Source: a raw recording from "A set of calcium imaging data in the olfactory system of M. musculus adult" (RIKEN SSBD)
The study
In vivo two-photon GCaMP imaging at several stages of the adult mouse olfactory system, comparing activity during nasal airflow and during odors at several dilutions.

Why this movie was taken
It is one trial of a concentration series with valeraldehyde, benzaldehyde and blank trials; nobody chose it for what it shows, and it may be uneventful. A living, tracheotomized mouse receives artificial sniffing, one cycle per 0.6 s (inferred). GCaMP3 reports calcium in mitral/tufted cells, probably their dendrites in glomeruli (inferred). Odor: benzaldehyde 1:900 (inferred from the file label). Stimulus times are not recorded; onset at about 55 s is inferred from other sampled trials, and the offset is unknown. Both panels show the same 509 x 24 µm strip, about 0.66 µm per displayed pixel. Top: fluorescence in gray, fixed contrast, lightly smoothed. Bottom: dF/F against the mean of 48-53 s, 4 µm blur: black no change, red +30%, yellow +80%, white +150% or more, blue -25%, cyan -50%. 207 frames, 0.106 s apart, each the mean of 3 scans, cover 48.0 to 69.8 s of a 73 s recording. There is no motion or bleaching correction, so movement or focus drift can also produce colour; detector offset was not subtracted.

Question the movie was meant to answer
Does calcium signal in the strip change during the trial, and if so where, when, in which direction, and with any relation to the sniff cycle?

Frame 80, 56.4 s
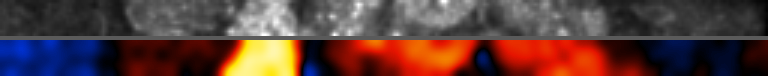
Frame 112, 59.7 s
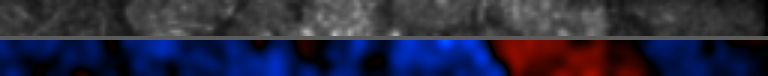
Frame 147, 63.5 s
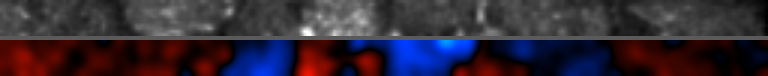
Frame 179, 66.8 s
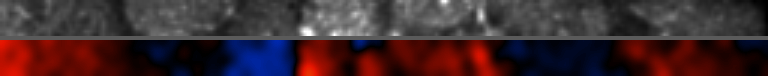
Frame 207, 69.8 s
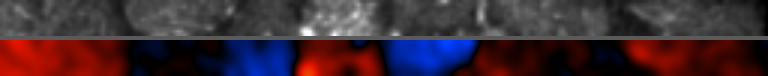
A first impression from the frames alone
The strongest responder stops during the probable odor and stays depressed for about 12 s with little recovery. Seen: the signal falls from above +100% through reference near 57.8 s, then stays about 10-15% low to the end. Other glomeruli switch state near 61 s and the right-hand central one regains pulses, but this one does neither. Established: peripheral adaptation reduces glomerular responses to prolonged odor. Inference: the drop below the airflow baseline could mean that tonic or airflow-driven input has been lost, through adapted receptors, depressed terminals or lasting inhibition. Its lack of recovery at the 61 s switch argues against inhibition that needs ongoing odor. My earlier notes report that the no-odor trial lacks this drop and that the 1:100 trial repeats it.

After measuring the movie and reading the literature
Strongly odor-driven glomerulus goes quiet for many seconds
In one mouse, the smell-processing unit most excited by benzaldehyde went quiet about three seconds into the odor, lost most of its background fluctuation, and stayed quiet to the end of the clip, about nine seconds after the odor probably ended.

The glomerulus left of the central pair answers benzaldehyde 1:900 with about +230% (gray scale), crosses its reference at 57.8 s while the odor is probably still on, and stays below it in every later frame. The raw colour map reads -11% at 58-61 s and -14% later, as the first reader said. The gray panel reads -24%; black levels differ, so the absolute fraction is unknown.

The tests that would settle the cause cannot be run: receptor-neuron input was not imaged, there is no reference channel, and the clip ends at 69.8 s. Cause and full duration are therefore untested.

What is seen beyond the first report is that the fluctuations go with the mean: SD falls from 6.0 to 1.9%. Because T was weakly sniff-locked beforehand, loss of airflow-locked output is clearer in C2 and R1. Counting with a criterion chosen afterwards, 7 of 10 strongly excited region-trials, in three glomeruli, go quiet after odor, against 0 of 18 weaker and 0 of 7 blank ones. T does so in 2 of its 3 strongly excited trials, both benzaldehyde. After valeraldehyde 1:300 it undershoots but recovers by about 67 s.

Several measurements go against a simple story. Three of 10 strong responders do not go quiet, one with a +198% peak. Five of 18 weaker cases go quiet during odor and recover at its end. T itself dips 18% near 57 s in valeraldehyde 1:8100 without being excited. Peak size and later minimum correlate at -0.84 overall, but ranks within a glomerulus run from -0.80 to +0.80. Excitation alone is not sufficient, and brief suppression does not need it.

Odor end is inferred: abrupt changes occur across the strip at 61.1-61.6 s in all four odor trials. Silence therefore starts about 3 s before and lasts about 9 s after. Averaging, smoothing, clipping and sub-pixel shift do not produce it; the adjacent glomerulus brightens meanwhile. The reference window affects the size of the drop, not the loss of fluctuation.

My inference, about even odds, is failure of T's own sensory drive by adaptation, depolarization block or retained odorant. Lasting inhibition or afterhyperpolarization remains a serious rival; the 61 s argument excludes only inhibition needing ongoing odor. The nearest opened paper, PMC4585128, shows minutes-long habituation of responses to later odor pulses. What is left is the quieting of background output. Input-level silencing, input-mirrored suppression and bulbar adaptation are known. The source paper could not be read. One mouse, single trials: real, modest, and an extension of known adaptation.

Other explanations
1. Lasting inhibition, or long afterhyperpolarization of mitral/tufted cells, about 30%. For: suppression without strong excitation during odor in 5 of 18 cases, and T's dip in valeraldehyde 1:8100. Against: those 5 recover at offset, whereas T does not; PMC8059884 found suppressed calcium nearly always came with reduced glutamate. The 61 s argument excludes only inhibition that needs ongoing odor.
2. Depression at receptor-neuron terminals, about 10%. Against: PMC4585128 found nerve-evoked responses unchanged after 30 s odor, in another protocol and at 1 min.
3. Residual odorant in nose or tubing: a variant of the best explanation that these data cannot separate.
4. Motion, focus, bleaching, or local hemodynamic/indicator change, about 10%. Against: neighbour of opposite sign, glomerulus-shaped boundary, loss of fluctuations, baseline restored in later trials (0.244, 0.237). A local hemodynamic contribution to the mean is not excluded without a reference channel.

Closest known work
PMC4585128 (opened, passages read; nearest): mitral/tufted GCaMP2 glomerular responses stay reduced for minutes after 30 s odor, attributed to receptor-neuron adaptation. Same: lasting reduction in excited glomeruli. Left as new here: the loss of background and sniff-locked fluctuation, not a smaller second odor response, and after about 6 s of odor.
PMC7198493 (opened, passages): receptor neurons silenced after burst firing, airflow-like stimulation included, in OMP-null slices; controls were not silenced.
PMC8059884 (opened, passages): glutamate input adapts more and loses inhalation coupling at high odor concentration; suppressed calcium mirrors input. Mostly during odor.
PMC8474650 (opened, passages): output adapts more than input; 2/500 glomerular measurements show off-increase then suppression, 9/500 suppression by odor. Favours bulbar processing.
PMC13116878 (opened, passages): basal glomerular activity depends partly on airflow and receptor-neuron spiking; no post-odor silence in passages read.
PMC7378796, PMC3610170, PMC4672005, PMC4863144 (opened, passages): sniff locking, habituation, intensity; no lasting post-odor silence in passages read.

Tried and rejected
Image shift, gap regions, sub-regions, duplicates and clipping: none explains the drop. 'Response size alone sets silence' was rejected (3 of 10 exceptions; inconsistent within-glomerulus ranks). A concentration rule for T could not be tested: only two benzaldehyde dilutions, with similar peaks (+212, +230%).
Processing: averaging 3 scans and display smoothing reduce noise equally before and after, so they cannot create a drop or selective quieting. The 5 s reference sets the zero: C2 and others drift or rise relative to it, and T itself varies by about 6-8% at baseline. The excerpt ends at 69.8 s, so total duration is unknown. Intensities come from 8-bit display frames with assumed gamma, not raw data; rectangles are not drawn glomeruli.

